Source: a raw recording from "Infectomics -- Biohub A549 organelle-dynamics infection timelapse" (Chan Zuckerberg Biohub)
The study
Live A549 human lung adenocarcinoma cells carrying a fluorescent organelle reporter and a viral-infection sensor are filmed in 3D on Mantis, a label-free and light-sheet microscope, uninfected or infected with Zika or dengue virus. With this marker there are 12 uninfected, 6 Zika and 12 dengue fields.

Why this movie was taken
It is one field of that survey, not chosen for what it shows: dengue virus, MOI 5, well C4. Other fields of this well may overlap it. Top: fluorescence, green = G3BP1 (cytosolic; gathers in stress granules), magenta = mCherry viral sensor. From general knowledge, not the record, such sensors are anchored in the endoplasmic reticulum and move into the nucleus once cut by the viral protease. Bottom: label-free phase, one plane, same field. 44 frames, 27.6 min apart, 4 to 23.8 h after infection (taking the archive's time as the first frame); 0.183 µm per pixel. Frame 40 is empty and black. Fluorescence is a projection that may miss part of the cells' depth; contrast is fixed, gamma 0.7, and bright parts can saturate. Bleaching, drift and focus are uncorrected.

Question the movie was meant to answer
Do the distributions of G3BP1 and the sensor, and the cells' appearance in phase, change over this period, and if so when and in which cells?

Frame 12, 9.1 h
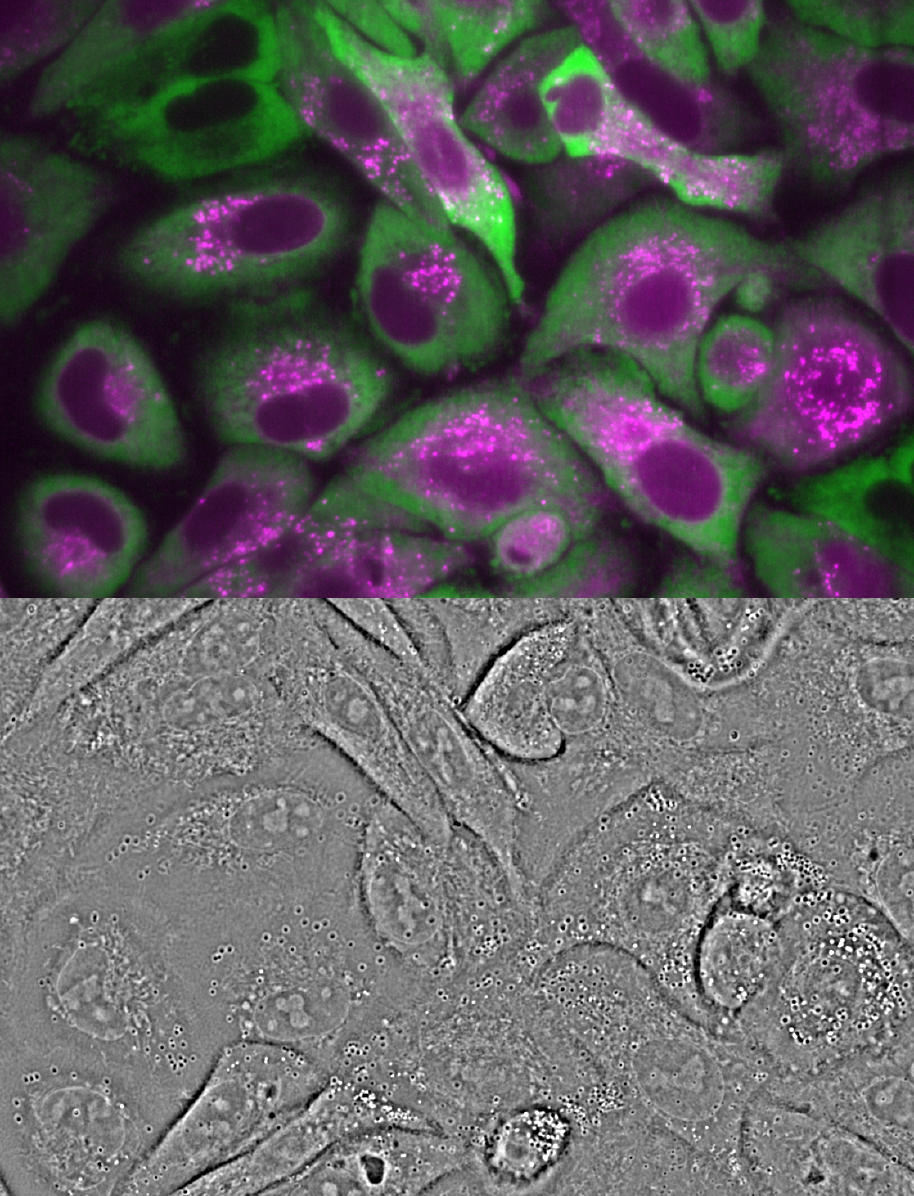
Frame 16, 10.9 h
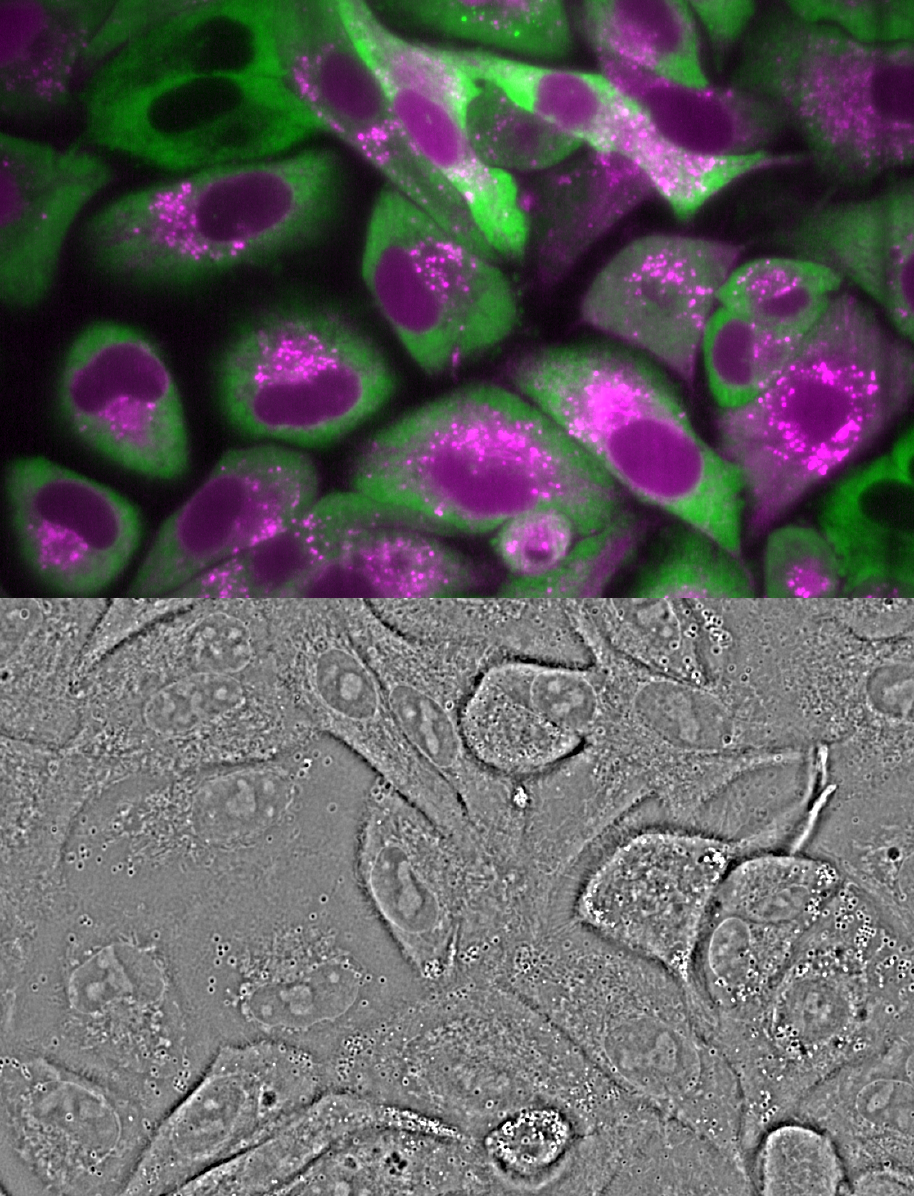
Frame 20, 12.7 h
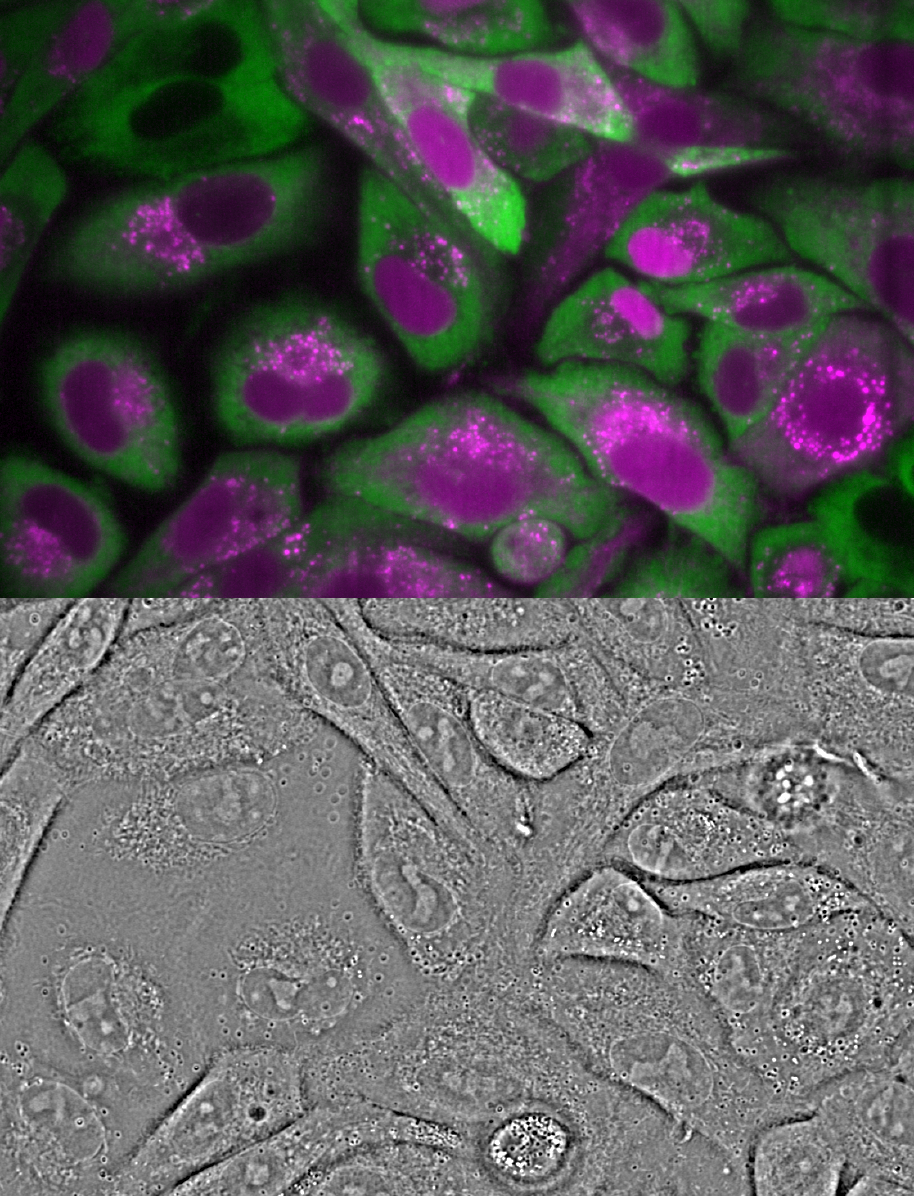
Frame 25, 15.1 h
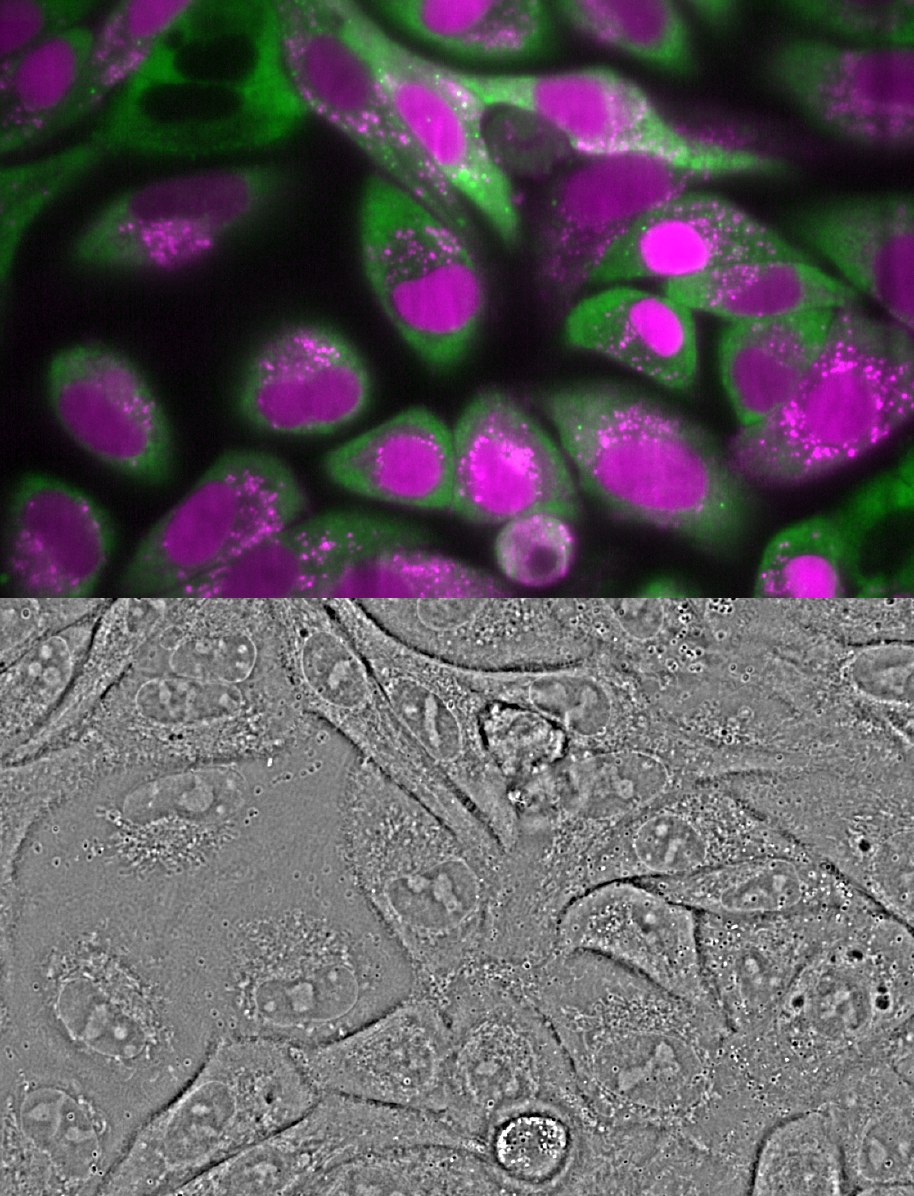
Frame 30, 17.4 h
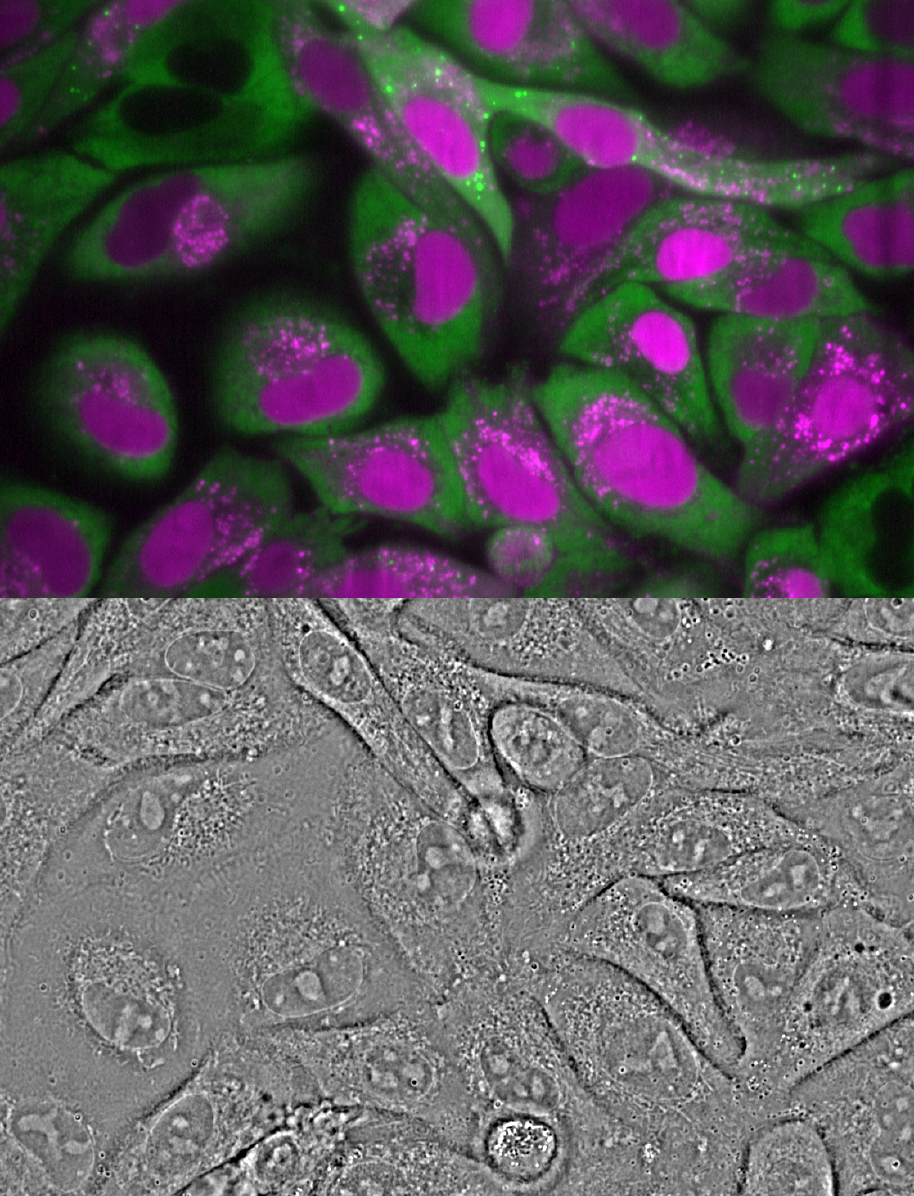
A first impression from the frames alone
Nuclear sensor keeps rising after mitosis, beyond quick re-import. Seen: the mother's nucleus brightens before she rounds. Her daughters' nuclei are bright at 11.8 h and look brighter still by 14.1-15.1 h, hours after they re-form, making them the brightest in the field. The lower pair's nuclei also end well above their mother's. Daughters born at 5.8 h and 9 h stayed dim. Established: envelope breakdown mixes soluble nuclear and cytoplasmic pools, and import refills new nuclei. Inference: re-import explains the first jump, but the later rise needs new cleavage, slow import or compaction. Mitotic ER remodelling might also expose uncut sensor to protease. If so, division would bias this sensor as a clock of infection.

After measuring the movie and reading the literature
Brightening after division mostly matches undivided neighbours
In dengue-infected cells the infection sensor steps up in daughter nuclei at division and keeps rising afterwards, but in 12 of 15 daughters the later rise in nuclear brightness was no greater than in undivided cells nearby; one measure in the brightest pair disagrees, so an effect of division is neither shown nor excluded.

The tests that would settle this, full 3D sums with a non-cleavable sensor or an inhibitor after cytokinesis, cannot be run on these movies. The best substitute, nuclear sums in the projection, came out against the simplest ordinary account.

What is seen: one infected cell's nucleus brightens from 0.18 to 0.44 before it rounds. Its daughters reach 0.74 and 0.67 by 11.8 h, stay flat for an hour, rise to about 0.87 by frame 22, and clip from frame 23. They are the brightest nuclei in the field; the mother was already rising faster than her neighbours.

At division, 7 of 9 daughters from five infected divisions step above every undivided cell measured over the same frames, some narrowly. For the bright pair, nuclear sum is similar before and after (1760; 1915-2208) in a smaller total nuclear area, while diffuse cytoplasmic red halves. Re-import into smaller nuclei fits; some extra release at mitosis is not excluded.

Afterwards, 12 of 15 infected daughters gain no more disc brightness than the undivided range: 7 of 8 in the main movie, 2 of 4 and 3 of 3 in two more fields of the same well. The daughters born at 5.8 and 9 h, said to stay dim, rise later too. Daughters in two uninfected fields do not. So the rise is shared by infected cells, divided or not.

Against this reading: the bright pair's nuclear sums rise x1.8-2.0 over frames 18-22, above all five undivided nuclei with two kinds of mask (x0.98-1.42 and x1.15-1.73), and their absolute gain over frames 20-22 is larger (0.19/0.22 against 0.07-0.14). Daughter B1 exceeds the undivided range in some windows, and two daughters in C_4_001001 edge up while the one undivided reference dims. Spreading daughters can inflate a projected sum (whole-cell green also rises, 3383 to 4326), but that is an inference.

Could the data handling have produced it? The projection may miss depth and confounds nuclear area with content; whole-cell green drops when cells round, so sums are not conserved. Clipping hides later differences. Shared flicker changes all nuclei. None of these explains why infected nuclei rise and uninfected ones do not.

The claim is limited to 15 daughters of one well, whose fields may overlap. Cause is untested. The nearest opened paper, PMC9640912, shows the hours-long nuclear rise of such a sensor in dengue infection, with no match for division terms. What is left is a possible step at division, probably ordinary.

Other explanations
- Division adds cut sensor (mitotic exposure of uncut sensor, or clearance of cut sensor): for it, 7 of 9 daughters step above all undivided references, nuclear share of the D cell's red goes from 0.34 to about 0.49, diffuse cytoplasmic red halves, and D sums later exceed undivided cells. Against: mother and daughter nuclear sums are similar at frames 18-20; the cytoplasmic red/green ring measure also falls in uninfected daughters; most later disc rises match undivided cells. About 20%.
- Faster infection in this one cell, unrelated to division: its nucleus already rose x2.9 before mitosis, against x1.3-2.2 in undivided cells. It could explain the extra D gain and is not separable from the rival above.
- Slow re-import: D is flat for an hour and then rises, which argues against it; not excluded.
- Compaction: daughter nuclei enlarge while brightening (red mask 1776 to 2757 px, 1393 to 2052 px), so it fits the first jump only.
- Optics: shared dips and steps affect all nuclei (frames 28-30, 37-39); cannot explain the trend, since uninfected nuclei do not rise.

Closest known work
- Nearest, opened: PMC9640912 (FlavER; passages read). ER-anchored fluorescent protein with an NLS, cut by dengue protease; nuclear signal starts about 8 h after infection and rises through 20 h in U2OS cells, mock cells flat. Same kind of readout (the construct in this archive is not stated) and same course. Differs: cell line; no match for mitosis, mitotic, cell division, dividing or cell cycle.
- PMC12336820, opened (passages): same reporter family, nuclear rise from about 12 h, used for cleavage kinetics; no passage on division found.
- PMC11203561, opened (one passage): SARS-CoV-2 ER-to-nucleus sensor; division mentioned only for plasmid entry.
Left as new: only a per-cell comparison of daughters with undivided cells, and the step at division. Mixing and re-import at mitosis is established knowledge, not taken from an opened paper.

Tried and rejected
- First half-maximum segmentation merged dim nuclei with cytoplasm; replaced by green- and red-based masks, which still disagree by up to about x1.8 in area.
- N/C ring measure depends on shape and neighbours; support only. One uninfected daughter gave N 0.46 there and another track 0.40 at one frame: probably misplaced discs, since adjacent frames read 0.20-0.24.
- Left out of the counts: pair V's step (mother disc unclear just before mitosis); cell Q (0.38 to 0.74, then 0.49; saturated neighbour beside it); late divisions near frames 33 and 42 (clipped). The bright cell in C_4_001001 clips from frame 14, hours before it divides.
- Other windows: B1/B2 over frames 18-38 are x3.70/2.60, undivided 1.55-2.71, so B1 again exceeds; over 14-30 neither does. LA at frame 35 relative to 25 is 1.43, undivided 1.18-1.37, while over 26-34 it is within range. The result depends somewhat on the window.
- One S daughter's disc falls to 0.21 at frame 30, possibly mistracked.

